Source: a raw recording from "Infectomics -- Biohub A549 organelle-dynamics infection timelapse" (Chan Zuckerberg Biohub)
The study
Live A549 human lung adenocarcinoma cells carrying fluorescent reporters are filmed on Mantis, a label-free and light-sheet microscope, to follow organelles during flavivirus infection. With this marker, the archive holds 45 Zika fields (MOI 5, five wells) and 9 uninfected fields (one well).

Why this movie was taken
It is one Zika (MOI 5) field of this systematic collection, not chosen for what it shows. Left: fluorescence, green = SEC61B (endoplasmic reticulum), magenta = pAL17 (viral infection reporter). From general knowledge, not the record, such sensors are ER-anchored and enter the nucleus once cut by the viral protease. Right: label-free phase of the same field, one plane. 57 frames, 30 min apart, 5 to 33 h after infection, taking the archive's 'hours post perturbation' as the first frame; 0.260 µm per pixel. The caption lists '9' for empty frames shown black, apparently frame number 9. Fluorescence is a projection that may not span the cells' depth, shown at gamma 0.7 with fixed contrast; bright parts can saturate. Bleaching, drift and focus are uncorrected. Fields of one well can overlap.

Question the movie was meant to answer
Do the ER marker, the infection reporter's location and brightness, and cell shape and number change over time after Zika virus is added, and if so when and in which cells?

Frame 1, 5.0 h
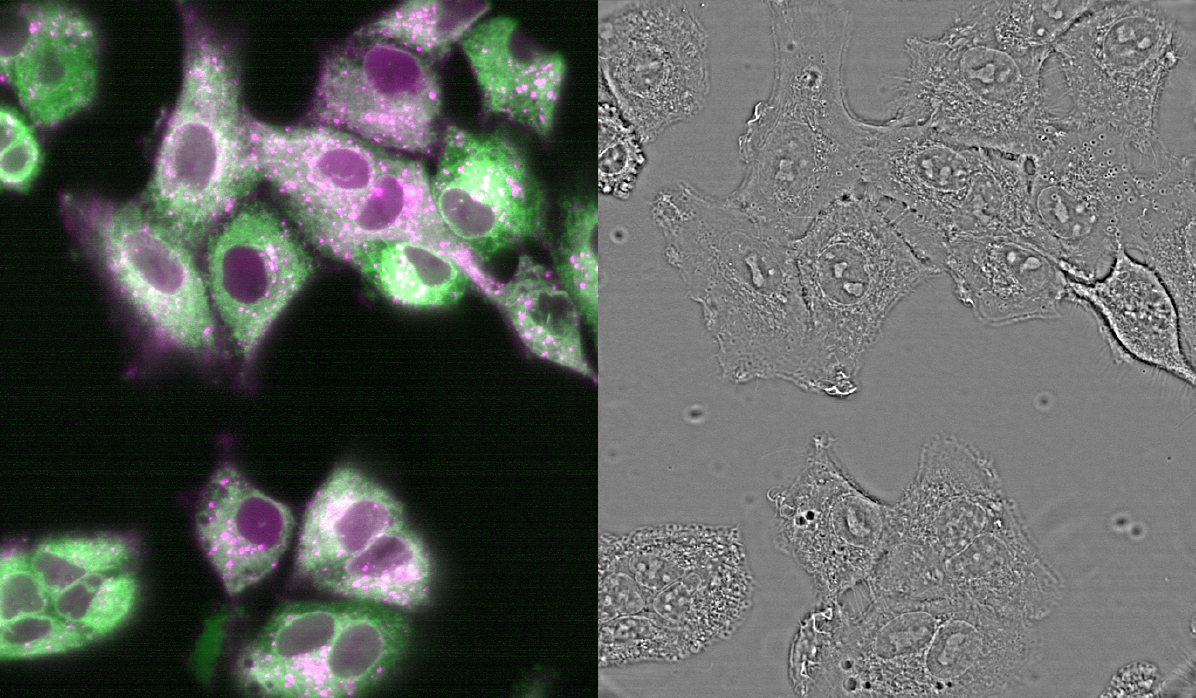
These A549 lung carcinoma cells carry two reporters that follow the organelle Zika depends on. SEC61B is a tail-anchored subunit of the translocon, the channel through which ribosomes thread new proteins into the ER, and it marks the ER and the continuous nuclear envelope. From other work, Zika enters by endocytosis, its RNA is translated into a polyprotein at the ER, its NS2B-NS3 protease cuts that polyprotein on the cytosolic side, and replication remodels ER membrane into vesicle packets. If pAL17 is an ER-anchored sensor, protease activity should release its fluorescent part into the nucleus.

At 5 h the cells look healthy. Most are spread flat, with ruffled edges and distinct nucleoli, and one slender, retracted cell is probably in mitosis: it has no nuclear outline, and its ER is excluded from an irregular central region likely to hold chromosomes. SEC61B fills the cytoplasm and rims nuclei without an obvious collapsed mass, but is densest beside the nucleus in some cells. Its level varies between neighbours, probably from unequal expression.

The reporter lies in the cytoplasm and in bright puncta, perhaps lysosomes or aggregates, yet several nuclei already contain diffuse signal. Uninfected fields show the same nuclear signal, puncta and dense juxtanuclear ER at this time, so all three are baseline. Infection should therefore be judged by each nucleus's change from here.

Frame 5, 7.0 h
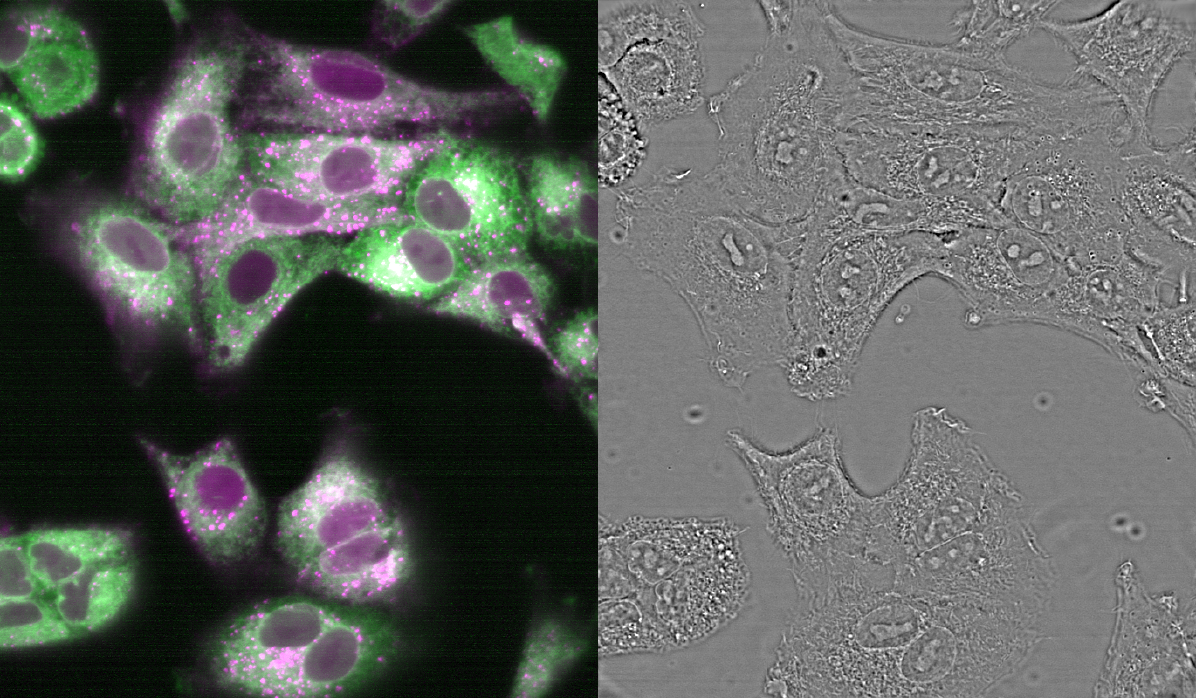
The cells are still growing and moving as healthy A549 cells do, and one has completed division. The slender cell in mitosis at 5 h becomes two rounded daughters by 5.5 h, which then flatten. The daughter nearer the cluster re-forms a compact nucleus by 6 h, lobed at first and smoother by 7 h, and trails a thin, reporter-rich process toward its sister, perhaps the remains of the intercellular bridge.

That new nucleus fills with reporter within about half an hour, arguing that the nuclear signal is real import of a soluble pool, rather than just out-of-focus cytoplasm. Whether protease or baseline leakage made that pool is unclear. Other nuclei show no clear stepwise gain, and SEC61B keeps its pattern, with dense juxtanuclear ER in the same bright cells. Neighbours meanwhile slide and spread, and the two nuclei in the central cluster move apart, suggesting two overlapping cells. Infection has not visibly altered the ER or stopped division.

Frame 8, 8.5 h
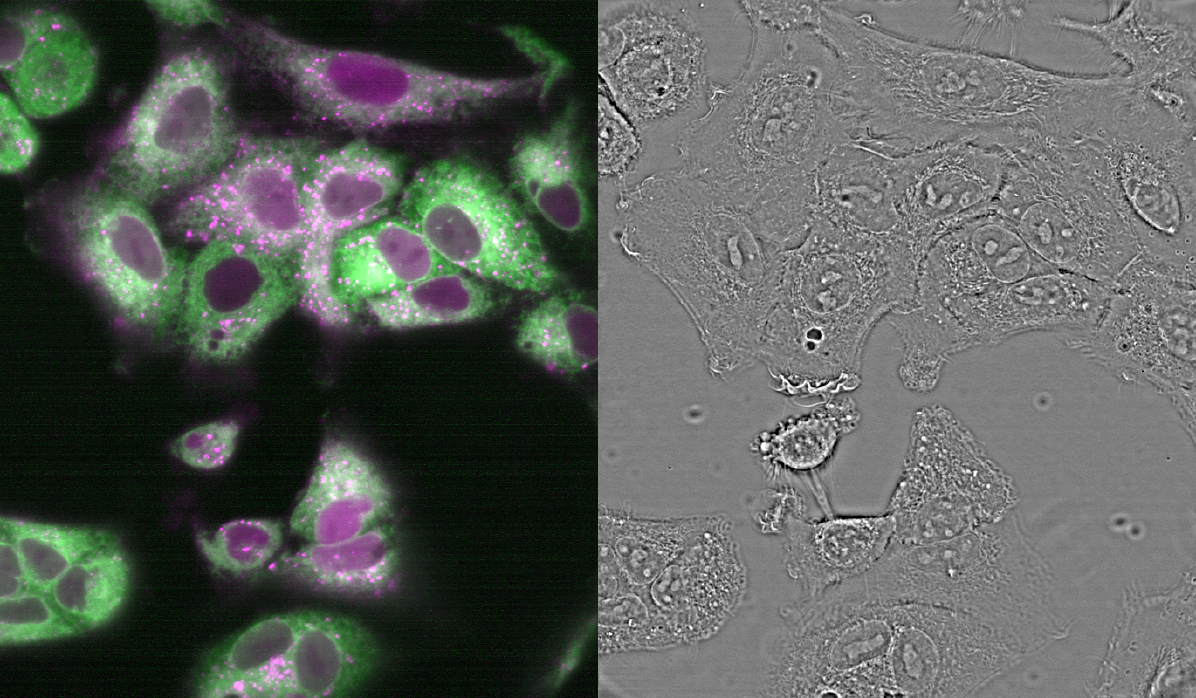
A second cell divides here, at about the pace of an uninfected A549 cell, so Zika has not visibly blocked mitosis. The isolated cell below the gap has an intact, reporter-filled nucleus at 7.5 h. By 8 h it is a sphere held by retraction fibres, its reporter spread through the cell with no distinct nucleus. By 8.5 h it has split into two daughters still linked by thin strands, and reporter is concentrated in the lower one's nucleus and in a smaller nuclear region of the upper one. Release at envelope breakdown and rapid re-import again fit a soluble, nuclear-targeted pool, but do not show that viral protease made it.

The cluster cell with a ruffling edge gains ER-excluding vacuoles just behind it, probably macropinosomes. A reporter-rich neighbour pushes a lamella between cells into the gap. The paired nuclei below look somewhat brighter with reporter, but they also overlap more, so this is not yet a clear infection signal. SEC61B keeps its pattern.

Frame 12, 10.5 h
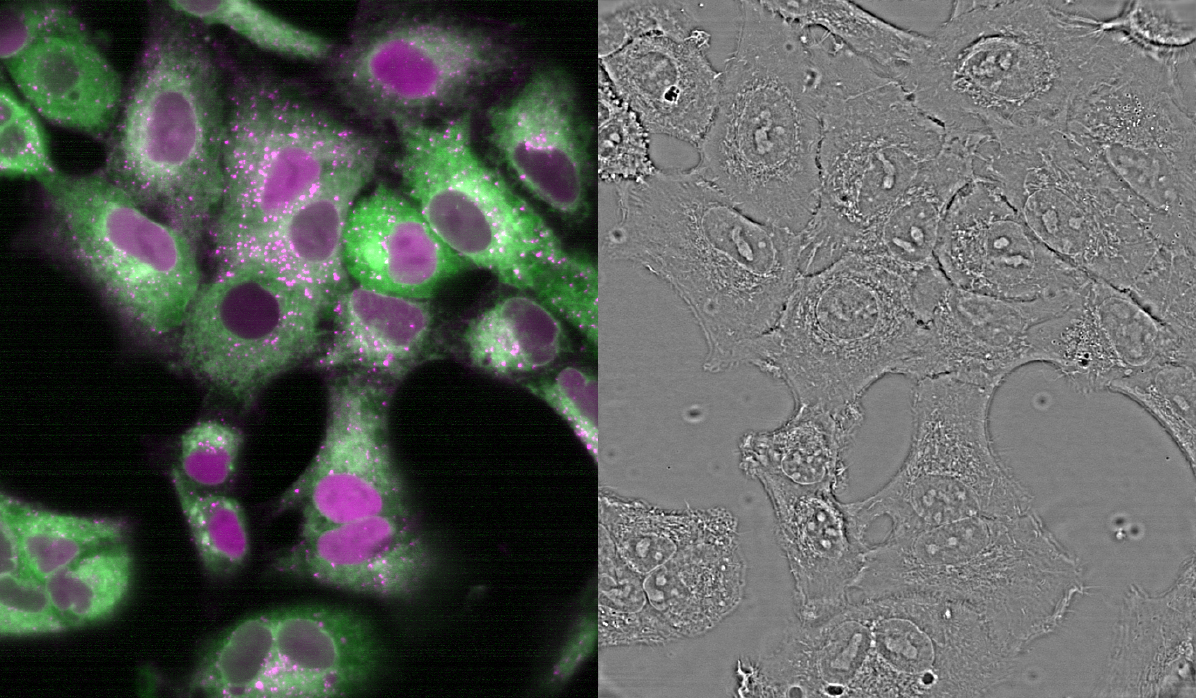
Reporter is now building up in some nuclei and not others, which fits the first protease activity in a subset of cells but does not prove it. The paired nuclei below the cluster brighten steadily from 8.5 to 10.5 h, the upper by about a quarter, while lying mostly side by side, so overlap now explains less of the gain. The ER-bright cell at the lower edge of the cluster gains even more, by about 40 percent, as reporter in the cytoplasm around its nucleus falls, the exchange expected if an ER-anchored sensor is being cut. The left-edge cluster cell gains about a third and the puncta-rich one brightens too, while the darkest cluster nucleus and several others stay dim. Rising reporter expression, or thickening of nuclei as cells contract, could also contribute; the long cell at the top of the cluster has shortened as its nucleus brightened.

The new daughters have rebuilt compact, reporter-filled nuclei. The lower daughter spreads while the upper stays compact and rough-surfaced.

The triangular cell meets the cluster's lamella by 9.5 h, bridging the gap. The ruffling cell loses its ruffle and its large vacuoles, consistent with macropinosomes shrinking. SEC61B shows no infection-like reorganisation; its dense juxtanuclear patch was already there.

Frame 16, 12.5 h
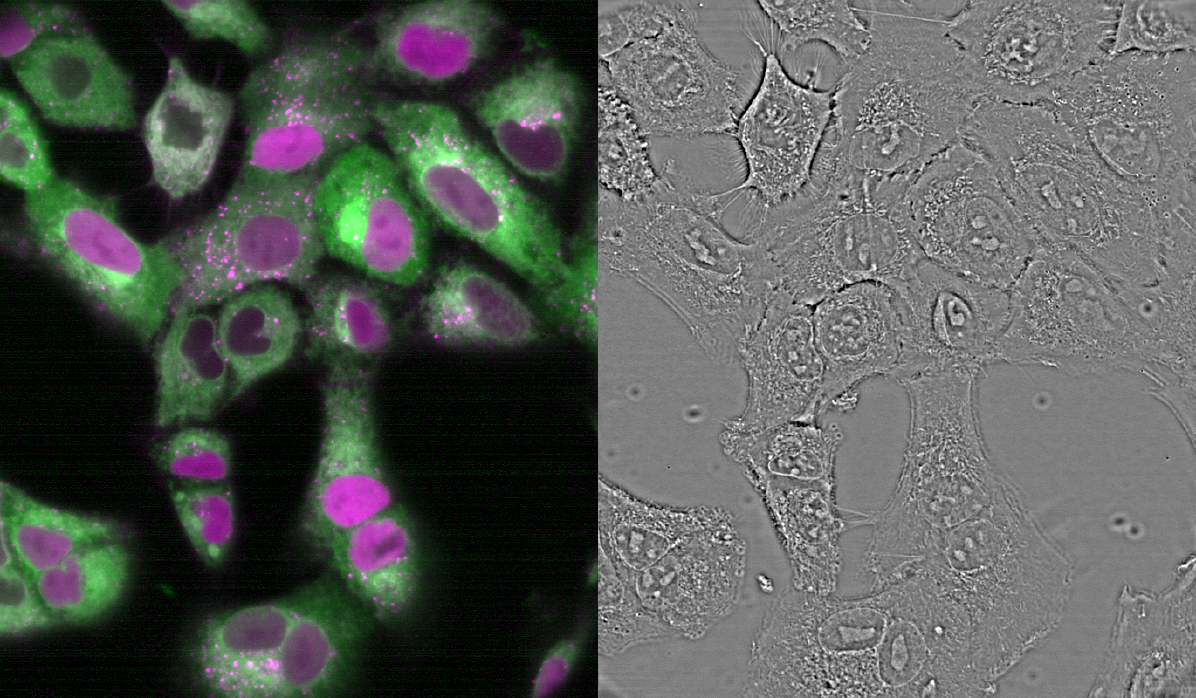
Reporter release now differs clearly between neighbours, and mitosis gives an internal check. The cell with the darkest cluster nucleus loses its nuclear boundary by 11 h, splits by 11.5 h and rebuilds two nuclei by 12 h, indented as young nuclei often are. Unlike the earlier daughters, these nuclei stay dark, so envelope breakdown alone does not fill a nucleus; this lineage simply has little soluble reporter. That could mean no protease activity yet, or low expression.

The upper puncta-rich cell's nucleus brightens through the interval while drawing away from its dimmer partner, making early sensor cleavage more plausible, although its flattening outline may concentrate signal too. The left-edge nucleus also gains by about a third while its cytoplasm fades. The small cell beneath the ER-bright one gains a compact, reporter-dense nucleus, but phase shows a sharp fold, so compression or early damage could explain it.

By 12.5 h the tall cell at the upper left of the cluster, spread until 12 h, has retracted on fibres, its nuclear reporter dispersed around an ER-excluding centre, as in mitosis. The long cell at the top, whose nucleus brightened earlier, keeps its nucleus filled. SEC61B's dense patch persists without convincing infection-specific remodelling.

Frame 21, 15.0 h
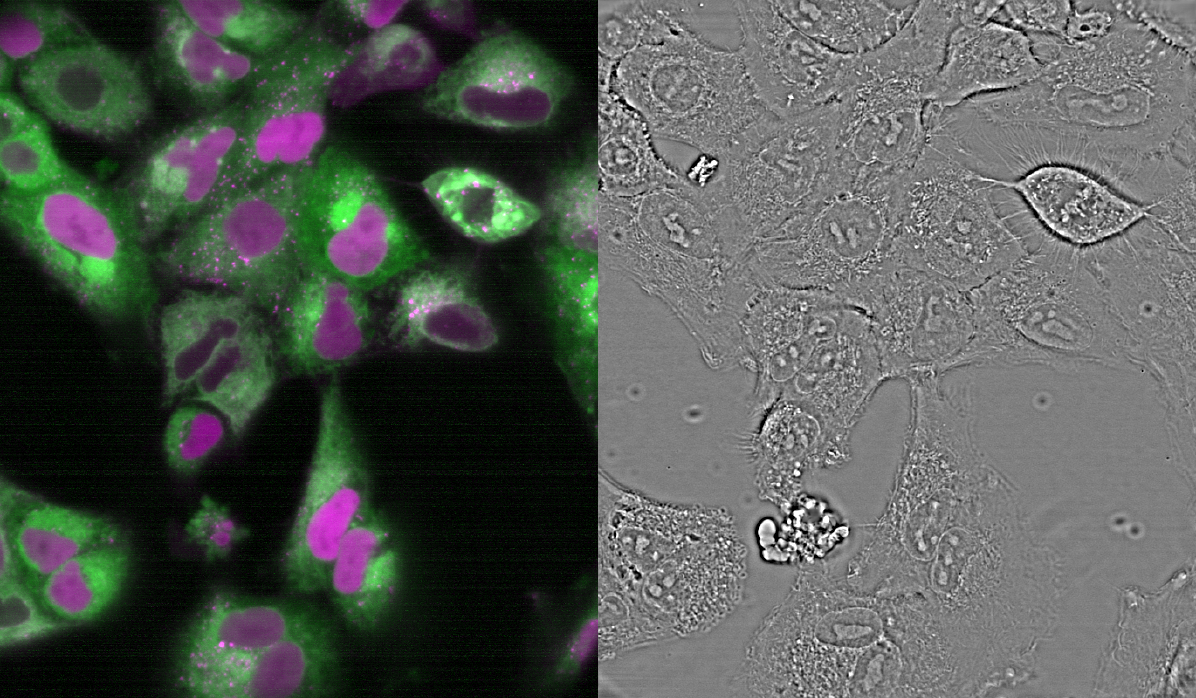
Division continues alongside the first clear cell death. The retracted upper-left cell splits by 13 h, and its daughters regain nuclear reporter by 13.5 h, so they inherited a soluble pool. Their nuclei then become lobed, the lower one folding around dense ER. The ER-bright puncta-rich cell on the right loses its nuclear reporter between 14 and 14.5 h, then contracts on retraction fibres around an ER-excluding centre, as in early mitosis. The long cell at the top disperses its reporter too, probably also dividing.

In the non-dividing ER-bright cell of the cluster, the dense SEC61B patch now indents a reporter-filled nucleus from about 14 h, the first cell here to pair strong nuclear reporter with an ER-dented nucleus. In uninfected fields nuclear reporter has mostly faded by this hour, so the sustained signal fits viral protease.

The lower of the 8.5 h daughters pulls in and blebs at 14.5 h, and by 15 h has broken into phase-bright fragments, as in apoptosis, while its equally reporter-filled sister survives. Virus could be the cause, but one death does not show it.

The small cell's nuclear fold vanishes as it spreads, so compression or recovery from mitosis fits better than damage. The dark-nucleus daughters still show no reporter gain.

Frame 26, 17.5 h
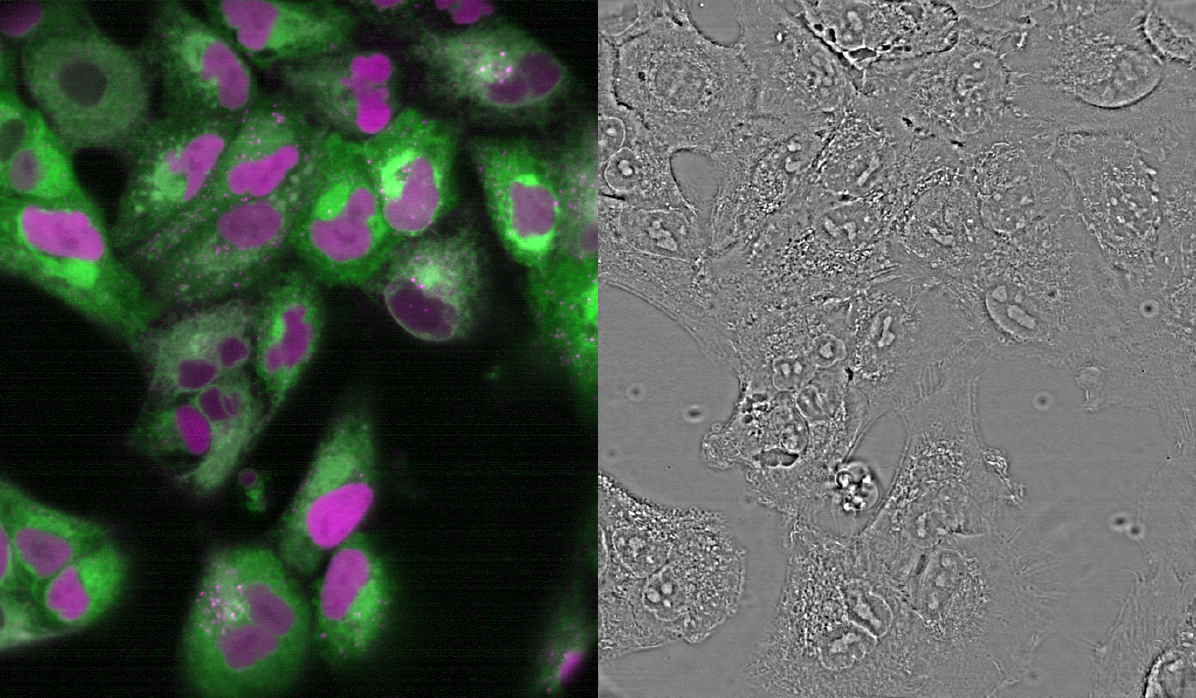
The ER-bright cell on the right completes mitosis, while nuclei elsewhere deform around local ER accumulations. Its two daughters are round at 15.5 h, refill their nuclei with reporter by 16 h and then flatten. Dense SEC61B caps surround or indent both new nuclei almost at once, so mitotic clumps probably reform there as the cells spread. The top cell also re-concentrates its reporter by 15.5 h, but I cannot identify a sister with confidence.

Cells that have not divided are more suggestive of infection. In the ER-bright cluster cell, the dense ER patch cuts a deeper notch into the reporter-filled nucleus, while nuclear reporter slips back by about a third. Beside the gap, ER gathers into a patch that dents a still-dark nucleus by 17.5 h. The dark-nucleus daughters become deeply lobed and only begin to gain reporter, by about half since 15.5 h. Zika is known to cluster ER on one side of the nucleus in A549 cells (PMC13288479), but crowding or post-mitotic reshaping could dent nuclei too.

The dead cell loses most of its fluorescence and swells a clear bubble, suggesting membrane failure. Its surviving sister gains vacuoles, probably endocytic. The paired bright nuclei separate into distinct cells, and the upper stays intensely reporter-filled without overlap.

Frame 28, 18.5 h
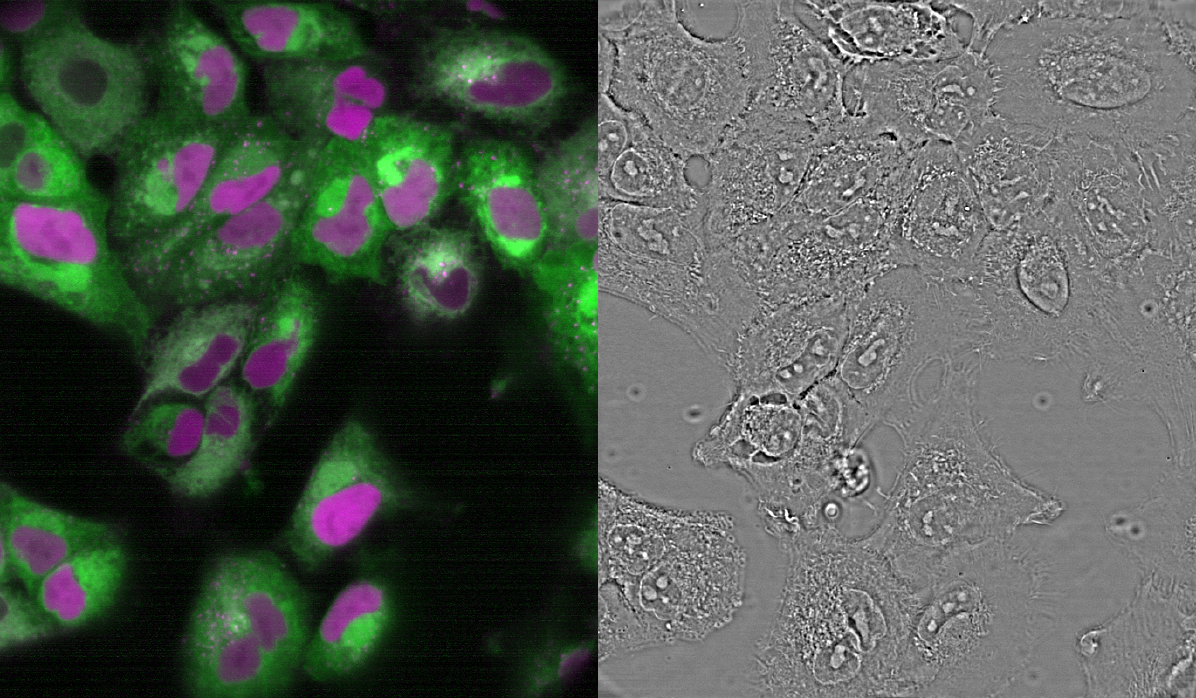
ER is deforming the nucleus more strongly in the non-dividing cell beside the gap, an infection candidate by shape alone. Its dent deepens from a shallow notch at 17.5 h to a near-crescent at 18.5 h, with SEC61B and reporter puncta packed into the hollow, while the whole cell draws in. In other work, Zika gathers ER into a cluster at the centrosome that becomes caged by vimentin (PMC13288479), which could press a nucleus into this shape, but contraction around the centrosome could do the same. The nucleus stays reporter-poor, so there is no matching sign of sensor cleavage. The ER-bright cluster cell still pairs a deep ER notch with a reporter-filled nucleus, though that reporter keeps slipping.

Elsewhere nuclear shape proves reversible. The ragged nucleus beside the dark-nucleus daughters rounds up, keeping only a tail toward its ER patch. The upper daughter's lobes become one dumbbell, and the far upper-right nucleus smooths into an oval. Lobing alone is therefore weak evidence of infection. Both dark-nucleus daughters now gain reporter, to about twice their 15 h level, so their darkness probably meant little cleavage so far rather than an absent sensor.

The brightest-nucleus cell extends a pointed lamella and its lower neighbour's nucleus curves around dense ER. The dead cell's remaining fluorescence nearly disappears.

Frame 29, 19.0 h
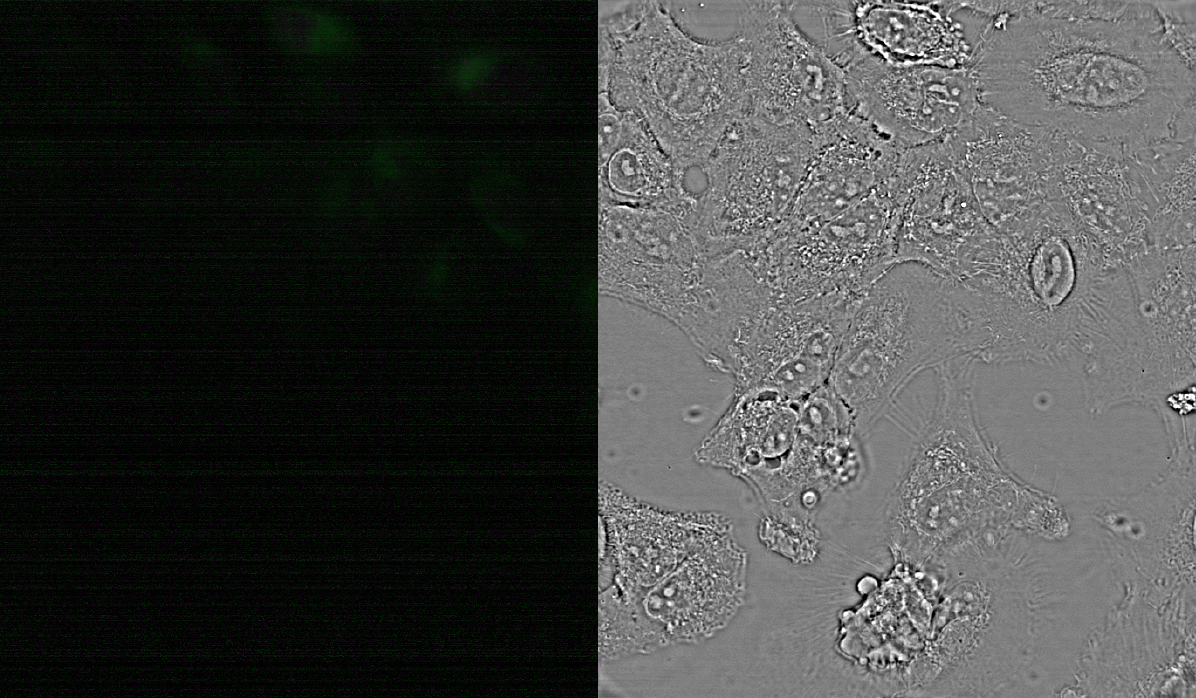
A second cell is probably dying, and quickly. The flat cell with two nuclear profiles, beside the brightest-nucleus cell's lower neighbour, collapses within half an hour into a rough, phase-bright mass ringed by blebs. Actomyosin contraction during apoptosis would produce this. Mitotic rounding fits less well, because earlier dividing cells formed smoother bodies on retraction fibres. At 18.5 h its nuclear reporter was moderate and its SEC61B had not collapsed, so neither marker clearly forecast this, and Zika remains only a possible cause. The neighbour keeps its nucleus and nucleoli.

Fluorescence nearly vanishes in every cell while phase shows most cells intact, so this is an imaging failure, not loss of ER or reporter. The infection candidate beside the gap keeps a sharply outlined oval nucleus, but phase cannot show whether its ER-filled dent persists. The upper-edge cell pulls in further on retraction fibres, perhaps before mitosis.

